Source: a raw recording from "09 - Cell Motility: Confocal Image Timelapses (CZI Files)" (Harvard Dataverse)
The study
Live cells carrying a constitutive red reporter were imaged hourly in hydrogels (3D culture inferred). Species, cell type and gel composition are not stated. Conditions are Control, Stiff and CondMed (inferred: untreated, stiffened gel, conditioned medium), each with three gels and three fields per gel, in four sessions.

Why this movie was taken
It is one recording of a motility collection, not chosen for what it shows: Control, gel 1, field 3, second session. Left, grey: red reporter used for cell tracking, maximum projection of 27 planes (nominal step 5.67 µm). Right: the same signal in red over brightfield (middle plane only), used by the authors to track gel drift. Both panels show one 639 µm field (10x/0.30; 1.07 µm/pixel). Ten frames, 1 h apart, labelled hours 15-24; what hour 0 marks is unknown. Contrast is fixed within the movie and the brightest parts saturate. Drift in xy and focus is uncorrected, so motion shared by the whole field is gel or stage drift. Cells may brighten or fade by entering or leaving the imaged depth; the projection hides depth movement. Lack of red does not mean lack of reporter. Large round outlines in brightfield are unidentified.

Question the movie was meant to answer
Do individual cells in the control hydrogel change position or shape over these hours, beyond any drift of the gel, and if so how?

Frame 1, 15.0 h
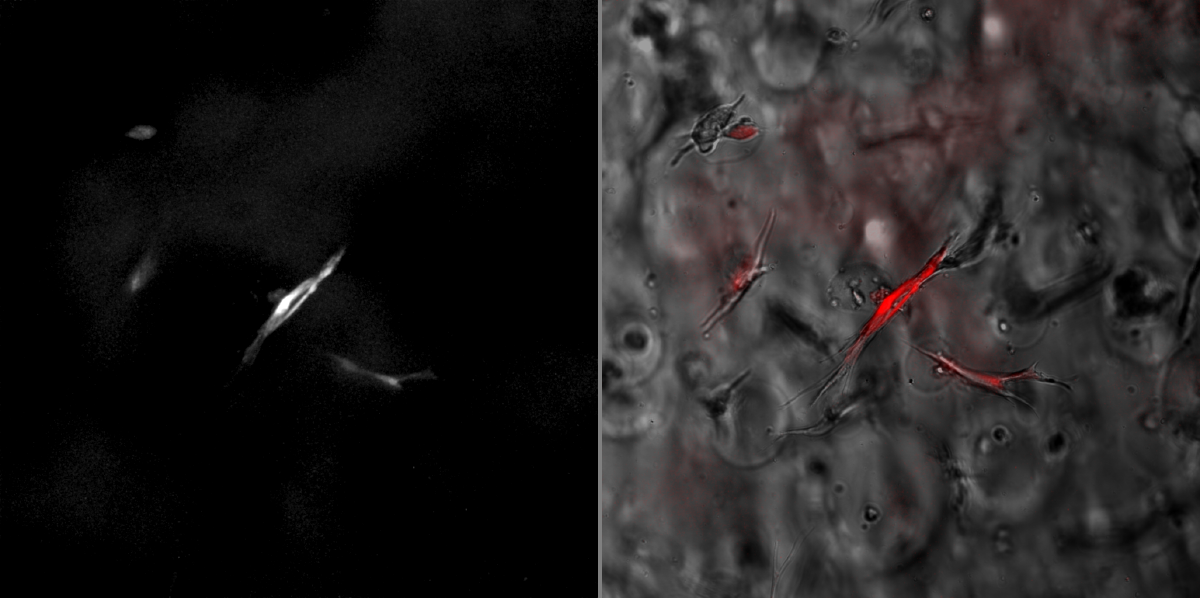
The cells here live inside a hydrogel, where a cell can move only by pushing out actin-rich processes, gripping the surrounding material and pulling its body forward with myosin. In other 3D gels, travel also depends on finding gaps or degrading the matrix, so a cell can reshape its processes for hours without going anywhere. The hourly series asks which happens in the control gel. The constitutive reporter marks where cell bodies are, and its brightness says nothing about activity.

At 15 h the labelled cells have already spread. The brightest, near the centre, is a spindle roughly 160 µm long, with thin processes that brightfield follows further along the same axis. This shape suggests a mesenchymal, fibroblast-like cell under tension, although its type is not stated. A dark slit divides it lengthwise, so it could be two cells lying side by side, and a small rounded lobe sits on its flank. The neighbour below it forks at one end, and a dimmer spindle lies to the other side. The upper labelled cell is compact, about 30 µm long, and lies against a branched cell with no visible reporter. Elongation gives these cells an axis, but one frame cannot show whether any is migrating.

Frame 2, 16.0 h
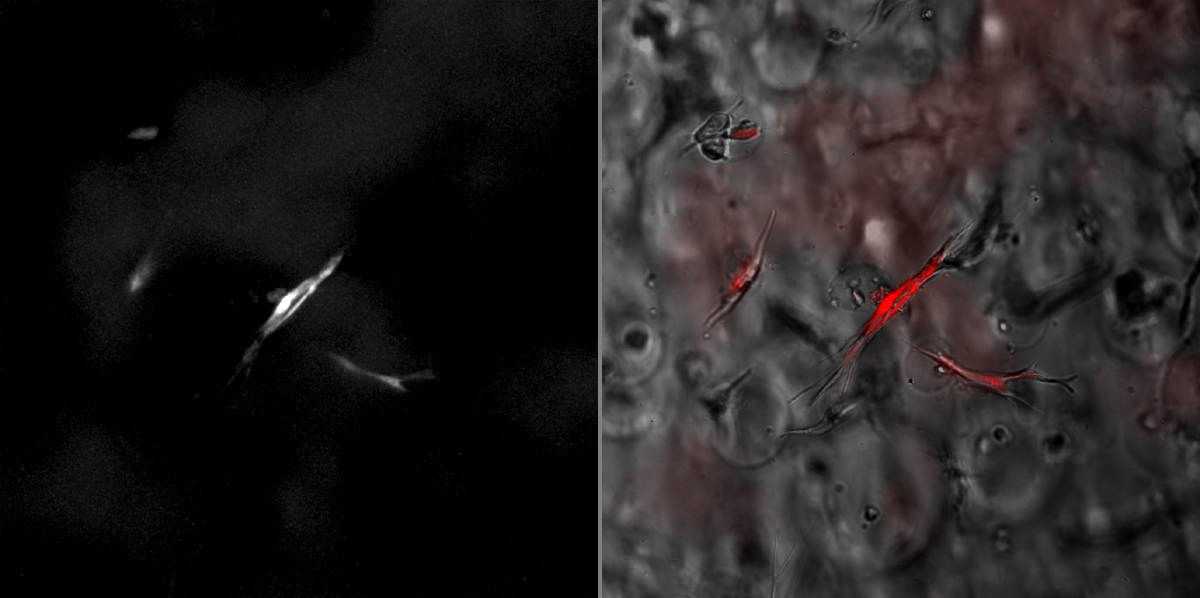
The cells are reworking their processes without carrying their bodies forward. The central spindle keeps its body and upper end in place, while reporter-filled strands become visible further along its frayed lower process. Brightfield fibres already reached that far at 15 h and their ends have not advanced. Reporter and haze also brighten at this hour in other gels of the same session, so thinly filled, existing processes have probably just become easier to detect. The dimmer spindle has lost the short arm that left its upper part at 15 h, probably by local retraction unless it slipped out of focus.

The clearest shape change is in the branched cell without visible reporter. A smooth lobe that bulged about 15 µm from its lower side at 15 h now spans roughly 30 µm, and a bright seam separates it from the paler upper part. The long lower process has faded to a blurred line along the same path. The cell has probably contracted and driven fluid into the lobe. Blebs elsewhere usually retract within a minute or two [PMC4632591], so hourly frames cannot show whether this is one lasting lobe or repeated blebbing. Two overlapping cells, early division, injury or a shift in depth remain possible. The labelled neighbour stays put, looking slightly slimmer, and the forked cell still spans nearly the same ground.

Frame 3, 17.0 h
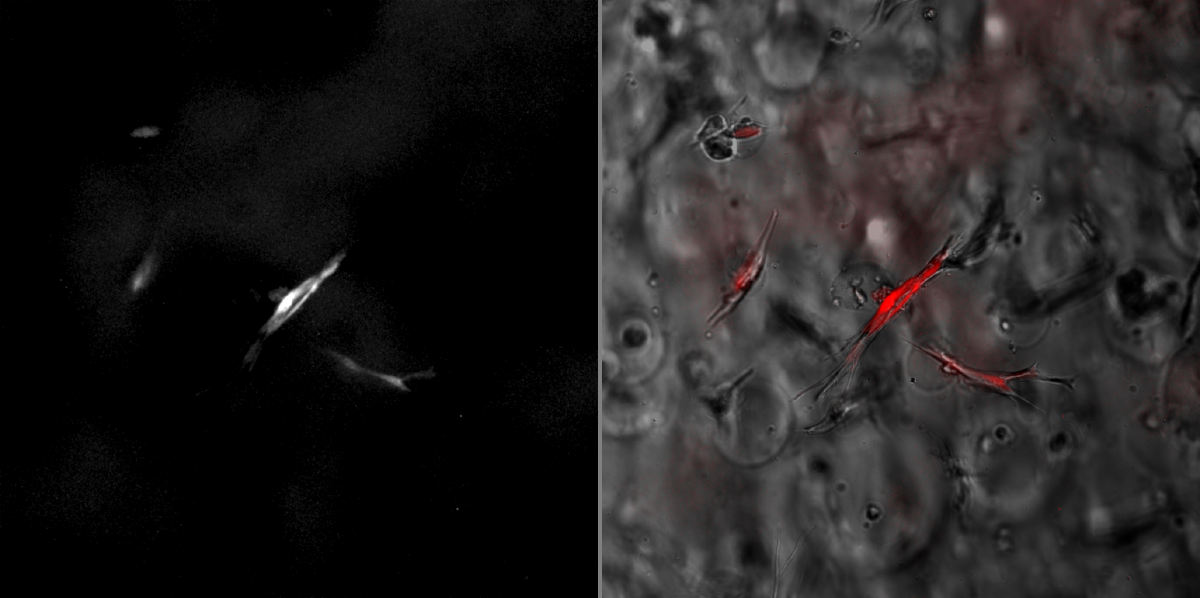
The thin cell just beyond the central spindle's lower end has pulled its long process back. Its tip now lies about 25 µm closer to its body, blunter and thicker, and a faint reporter spot moves back with it. A trace of the old path persists beyond the new end. The cell has probably released a distal attachment and shortened, since the change appears in both brightfield and reporter.

The central spindle holds its ground. Its reporter-filled strands look shorter than at 16 h, but they end about where they did at 15 h, when the field was similarly bright, and all reporter in this and other gels has dimmed over the hour. Its outer fibre still spans the same ground in brightfield and keeps a speck of reporter far out, so there is no good evidence that the process withdrew.

The branched cell without visible reporter has rounded further: the lobes form smoother, swollen outlines, with a dark granular compartment about 30 µm across beneath a paler one and thin processes still attached. That fits continued contraction with pressure-driven swelling, but injury, death, entry into division or two overlapping cells remain possible. Its labelled neighbour, the dimmer spindle and the forked cell stay almost in place; the whole field moves only about 2 µm.

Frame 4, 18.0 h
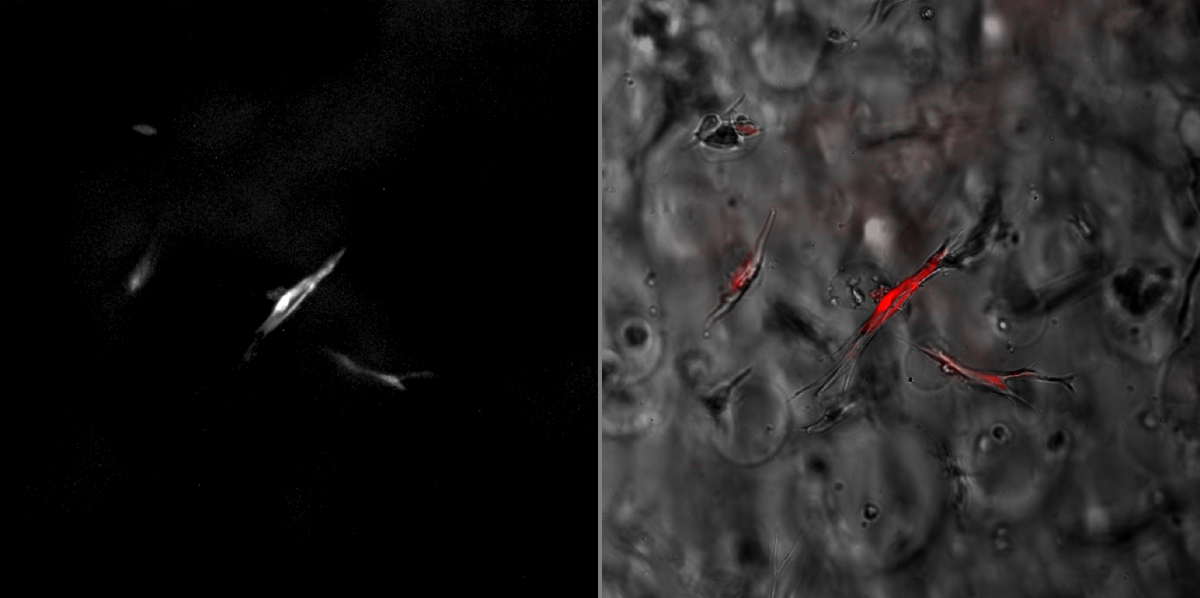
The branched cell without visible reporter has partly lost its swollen form. The rounded lower compartment of 17 h has flattened into an angular dark body drawn between attached corners, while a smooth, paler oval still sits beside it. If the lower lobe was pressure-driven, the cortex has probably pulled it in and the cell may be re-spreading, although collapse after injury or a depth change could look similar. The two outlines could also be two overlapping cells, so division cannot be ruled out from this frame. Its labelled neighbour has tilted by roughly 18° and shortened by about 5 µm, in brightfield as well as reporter, so the two cells may be pulling on each other or on shared gel.

The central spindle's lower process looks narrower and patchier in reporter, but every labelled cell here, and cells in other gels of the session, dim at this hour, while the brightfield fibres run as far as before. This gives no evidence of real thinning. The spindle's body moves about 3 µm, nearly all of it shared with the surrounding gel, and the forked cell and dimmer spindle also hold their positions. The thin cell's shortened process stays short.

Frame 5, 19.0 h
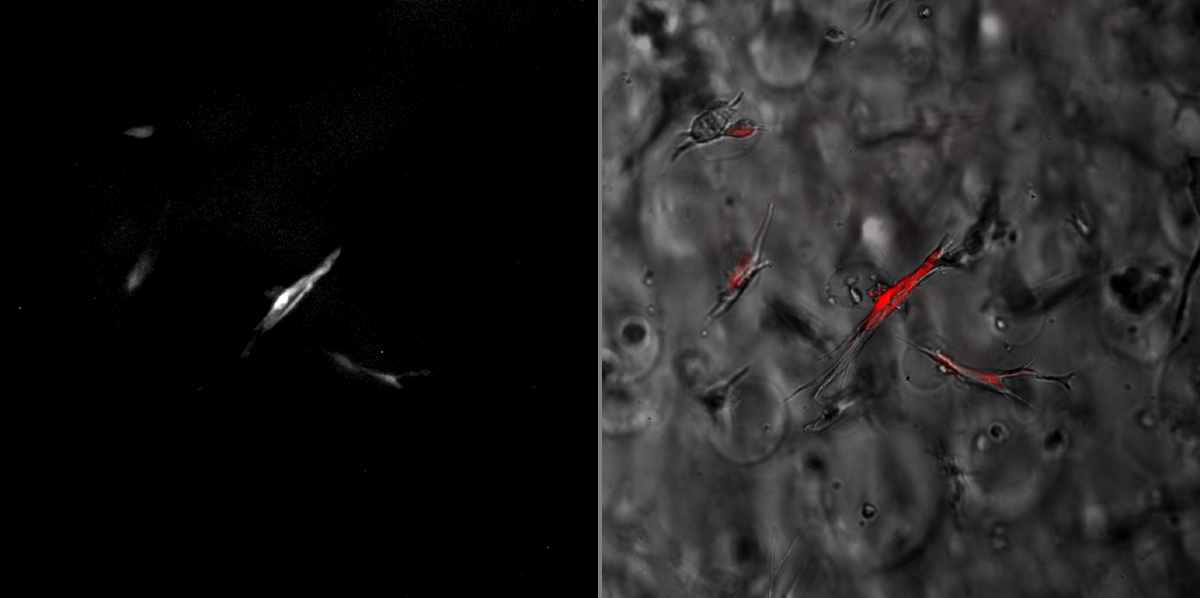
The branched cell without visible reporter has re-spread. The seam and the separate rounded outlines are gone, and its body has become a single stretched oval with visible internal texture, tapering into a sharp lower process that reaches roughly 30 µm beyond it, while the upper process remains. A faint, blurred process lay on that path at 18 h, so it may have thickened or come into focus rather than grown anew. Return to one elongated outline argues against both death and a completed division, and favours reversible contraction and swelling, with the lobes probably reabsorbed as the cell regained its grip.

Its labelled neighbour has swung back by about the same angle, fitting a shared mechanical link, though contact alone proves no pulling. The dimmer spindle again shows a short side arm in brightfield, in nearly the same place as the one seen at 15 h and absent since, so it has probably re-extended a local protrusion unless focus revealed it. The thin cell's shortened process now ends in a rounded tip. The central spindle keeps its body in place, but the reporter speck on its outermost fibre has moved roughly 6 µm toward the body. Remodelling continues without clear travel.

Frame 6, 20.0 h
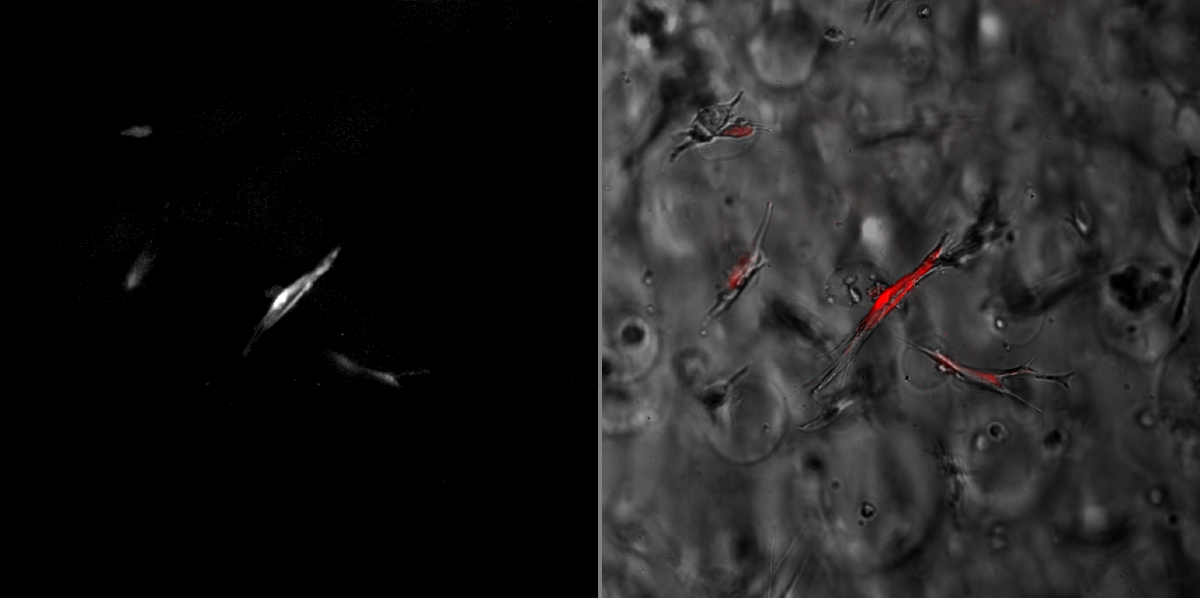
The central spindle is drawing material back along one anchored process. The reporter speck on its outermost lower fibre has moved another 9 µm or so toward the body, and the thick, dark part of that fibre ends roughly 10 µm closer in brightfield, leaving only a faint, dotted strand to the old end point. Agreement between the two signals favours real withdrawal of cytoplasm over loss of focus, with a thin membrane tether or track left in the gel. The main reporter taper keeps about the same end. It looks slightly more continuous than at 19 h, but the whole field is now at its dimmest so far, so neither refilling nor thinning can be read from it.

The branched cell without visible reporter has lost its full oval outline and become angular and star-like while its processes stay in place, and a bright seam again sets off a dark lower wedge. It may be pulling against held attachments, so its recovered shape at 19 h was not a settled state. A depth change remains possible. The labelled neighbour lengthens slightly toward it. The forked cell keeps its body and branch ends within a few micrometres and neighbouring landmarks move about 1 µm, so there is neither clear migration nor appreciable drift.

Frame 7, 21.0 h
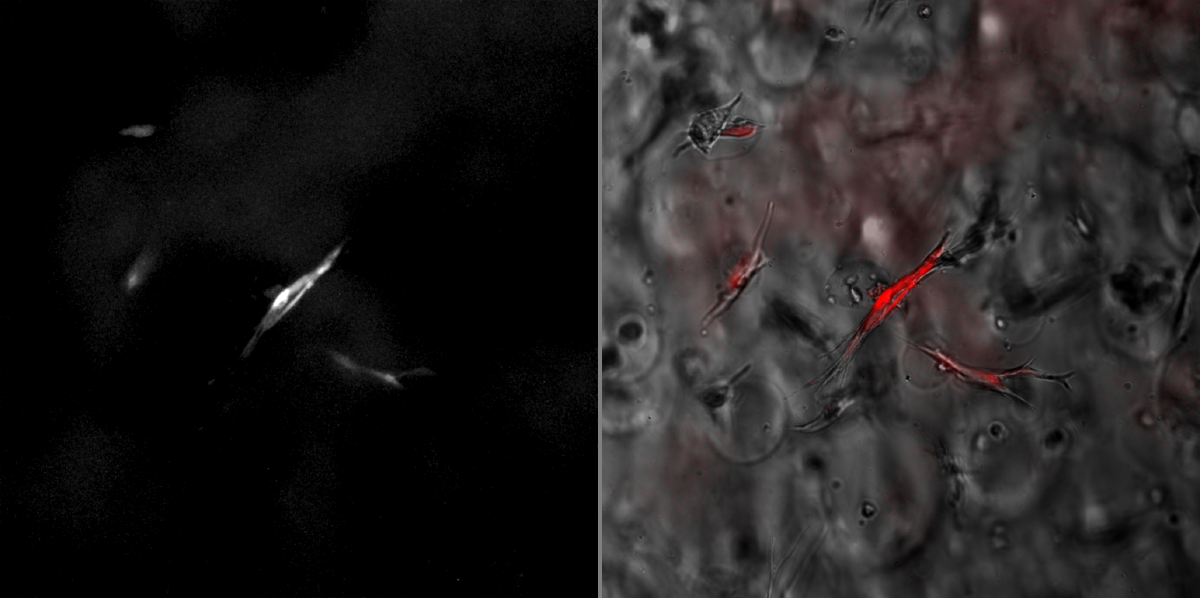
The branched cell without visible reporter is changing shape against held attachments. Its star-like outline has filled out into a many-sided body with granular texture, and a new pointed corner now extends about 15 µm on the lower side. The long lower process looks slightly thinner and shorter, and the upper process joins the body through a broader base. It has probably shifted cytoplasm from one arm into the body while keeping hold through the others, although refocusing could alter the outline. Its labelled neighbour lengthens by about 3 µm but does not tilt, so this change gives no new sign of mechanical coupling.

The central spindle keeps its body in place. The reporter speck on its outermost lower fibre creeps a few micrometres further inward. Reporter signal and haze recover across this and other gels of the session at this hour, so the apparent gain at the spindle's upper tip probably reflects dim ends becoming visible. The thin cell beyond the lower end has re-extended its process by several micrometres, ending in a fine point instead of a blunt tip. The forked cell's lower branch looks perhaps 10 µm shorter, probably a local retraction, while its body stays put.

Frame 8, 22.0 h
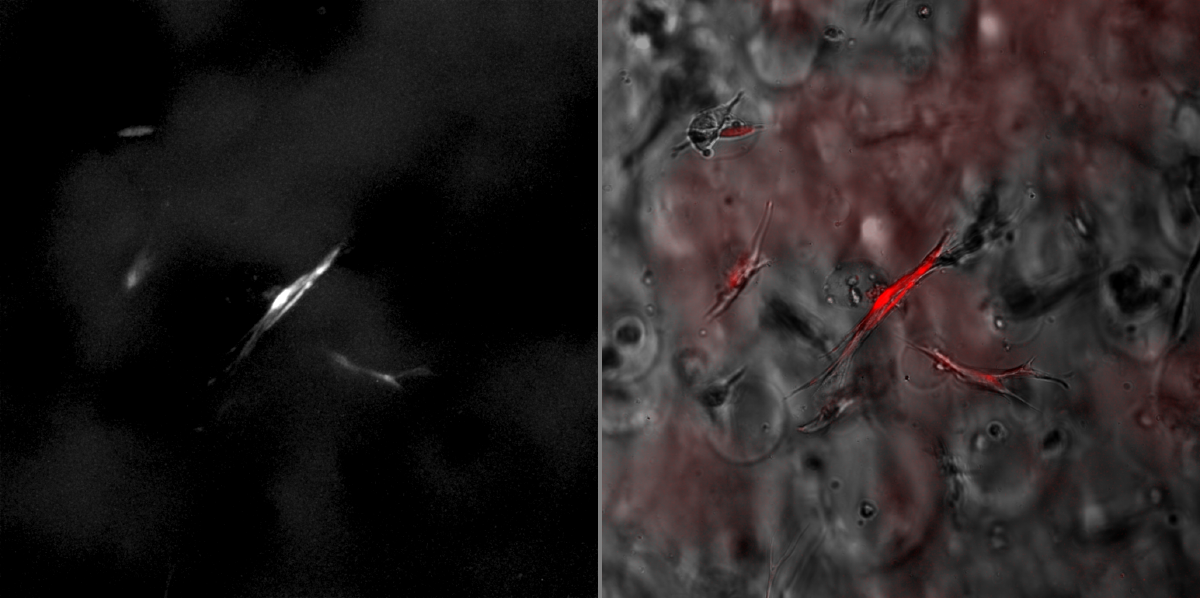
The central spindle may be re-extending along an old track without shifting its body. The dark part of its outermost lower fibre reaches roughly 15 µm further in brightfield than at 21 h, back over ground where only a faint strand had remained, although recovered focus could look the same. The reporter speck on that fibre does not move with it. Reporter elsewhere in the lower process looks longer, but signal brightens in every gel of the session at this hour, so that gain is not evidence of growth. The body keeps its width within about 1 µm, and the upper tip has not advanced, so the slight extension suggested at 21 h is not supported.

The branched cell without visible reporter has become rounder, and a round bulge about 10 µm across sits on its lower side, where the pointed corner was, while its thin processes remain. This fits renewed contraction with a bleb, resembling the earlier swelling on a smaller scale. Its labelled neighbour has narrowed by about 2 µm and lengthened by about 3 µm, mostly at the end facing the branched cell. The thin cell has given up its small gain of the previous hour. The forked cell holds its body and main branches within about 5 µm, so drift is slight.

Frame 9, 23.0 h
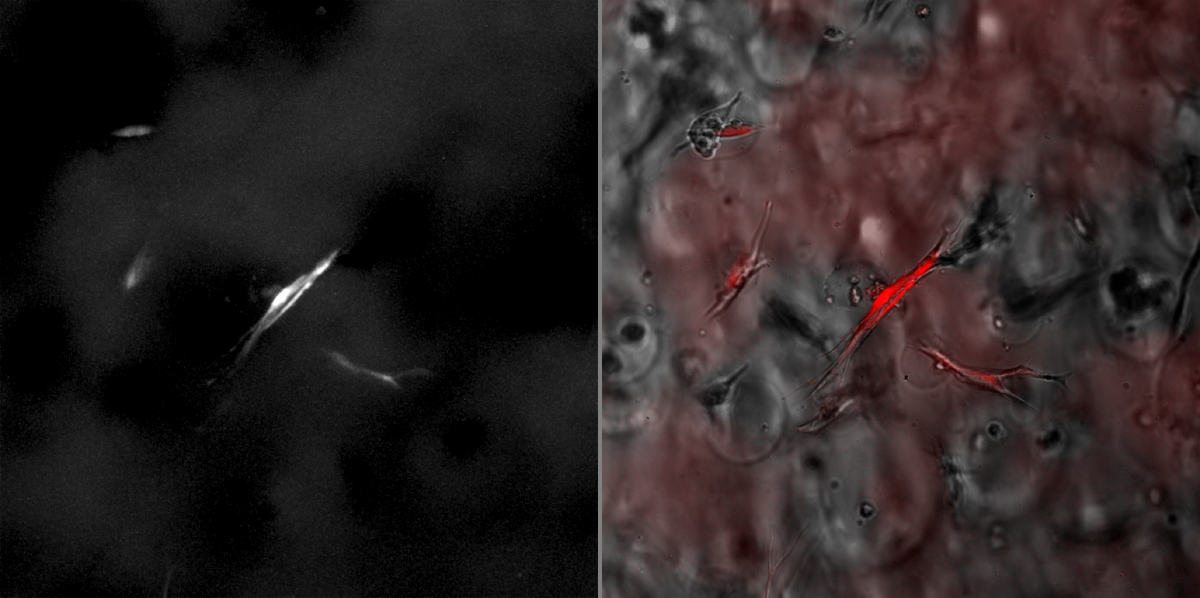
The branched cell without visible reporter is still swelling in place. Its lower side, which carried one small round bulge at 22 h, now bears a cluster of rounded lobes around a granular, vacuole-like interior, while its thin processes stay attached. Pressure has probably pushed membrane off the cortex at several sites as myosin tightens the body against held anchors. This resembles the earlier swelling, which resolved, but the more broken-up texture means injury or early death cannot be excluded. Its labelled neighbour keeps its far end in place while the end facing the branched cell advances by about 5 µm.

The central spindle has lost its gain of 22 h: the dark part of the outermost brightfield fibre ends roughly 20 µm closer to the body, again leaving a faint strand to the old end point, and the reporter speck on it has not moved. Loss of focus could thin such a fine fibre, but probing followed by withdrawal along a retained track fits its earlier behaviour. The forked cell's end nearest the spindle also looks about 10 µm shorter. Bodies and landmarks hold still, so there is no clear migration.

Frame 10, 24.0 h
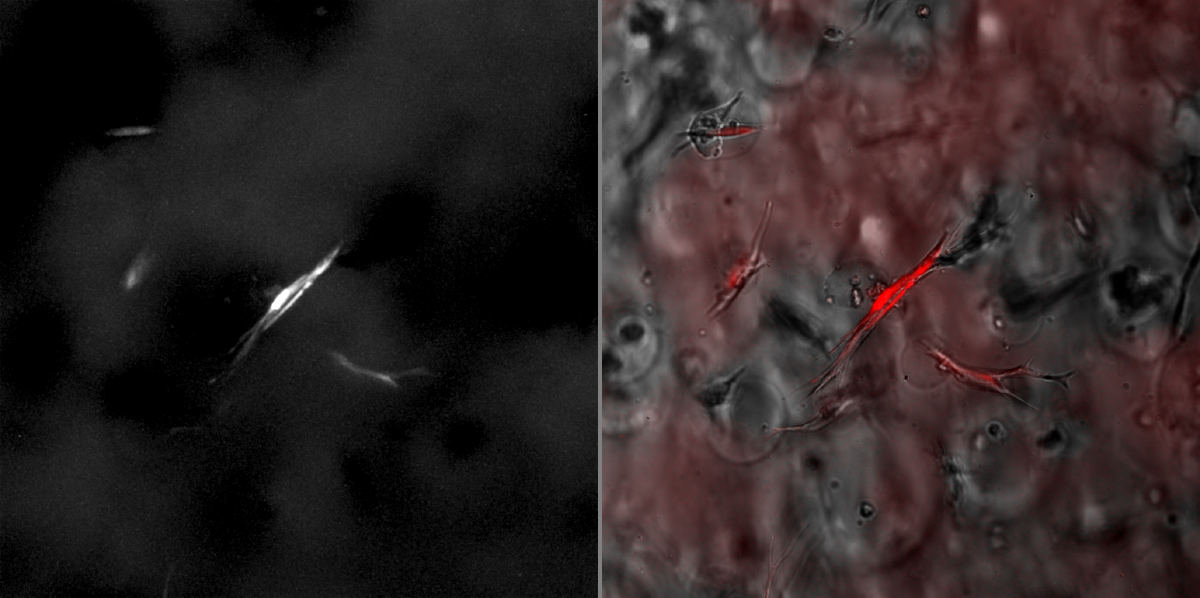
The clearest change is in the thin cell just beyond the central spindle's lower end, which stretches out a process. Its tip reaches roughly 25 µm further away from the spindle in brightfield, and faint reporter now marks it, back to about where it ended at 15-16 h. Both signals changing favours protrusion, though a move into better focus could contribute. Its body does not clearly follow.

The forked cell keeps withdrawing the end nearest the spindle, by perhaps 10 µm, while one prong of its opposite, split tip gains only about 5 µm. This resembles early rear release, but the body barely shifts.

The branched cell without visible reporter has exchanged part of its dark, granular body for a clearer, smooth-edged lobe, with processes still attached. It is probably still blebbing, but hydraulic swelling or injury remain possible, and no recovery is visible. Its labelled neighbour slims and lengthens from about 42 to 50 µm, almost all at the end that now overlaps the branched cell in projection.

The central spindle and nearby landmarks stay put. With the field's own 6 µm drift removed, labelled cell bodies end within about 5 µm of where they began, so over nine hours these cells mainly remodel processes around anchored bodies.

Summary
Cells in this gel appear to hold it with actin-rich processes and pull with myosin. These molecules were not imaged, so that mechanism comes from other 3D cultures. From 15 to 24 h the cells repeatedly extended, thinned and withdrew processes while their bodies stayed nearly in place.

The thin cell beyond the central spindle withdrew its process by about 25 µm at 17 h and regained that ground at 24 h. On the spindle's outermost lower fibre, a reporter-filled speck moved about 20 µm toward the body between 16 and 21 h, while a faint strand stayed behind. Most other changes in the spindle's reporter length are not reliable: signal peaked at 16 h, fell to 20 h and rose to 24 h in this gel and in two other control gels of the session at the same hours, so imaging conditions, not refilling, explain most of them. The branched cell without visible reporter carried a lobe at 15 h, swelled at 16-17 h, re-spread at 19 h and became lobed again at 22-24 h, ending unrecovered. Contraction with pressure-driven swelling is probable, but injury remains possible. The dimmer spindle lost a short side arm at 16 h and regained it at 19 h. The forked cell withdrew the end nearest the spindle by about 20 µm at 23-24 h. The compact labelled cell slimmed and lengthened from about 30 to 50 µm, mostly after 19 h.

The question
Largely answered for these cells. Shape changes are clear: compare 15, 17, 19 and 24 h for the branched cell, 15 and 24 h for its labelled neighbour, 16, 17 and 24 h for the thin cell, and 22 and 24 h for the forked cell. Body migration is not evident. The field drifts by about 6 µm; with that removed, labelled bodies move about 1-5 µm in nine hours. The largest shift belongs to the labelled neighbour and comes from extension at one end. In a field of another control gel, labelled cells also end within about 3 µm of their starting places. Few cells, hourly sampling and hidden depth movement limit the answer, and these fields cannot represent every control gel.

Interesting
1. The thin cell's process already reached far out at 15-16 h, was shorter at 17-23 h, and regained nearly the same ground at 24 h. The spindle's outer fibre also changed along an unchanged path. Cells may reuse tracks or retained adhesions. Confidence is moderate because focus could contribute. Imaging membrane and matrix every few minutes in 3D would test it.

2. The speck on the spindle's outer fibre moved inward at up to about 9 µm per hour and then stopped from 21 h. It may be cytoplasm collapsing from a retracting process or a carried swelling. Confidence is high for the movement, low for the mechanism. Faster imaging with actin and membrane labels would separate these.

3. The compact labelled cell extends mainly toward and across the branched cell as that cell rounds again, and it tilted by about 18° for one hour as the first swelling collapsed. It might be using its neighbour as a substrate or responding to its pull. Confidence is high for elongation, low for interaction. Membrane labels would show contact, while laser cutting of one cell would test mechanical coupling.

4. Several cells lie against large round outlines, including the forked cell's near end and the branched cell's swelling lobe. If these are material boundaries, they could guide or confine processes. Confidence is low because one brightfield plane cannot establish contact. Labelling the gel and tracking processes relative to boundaries in 3D would test it.

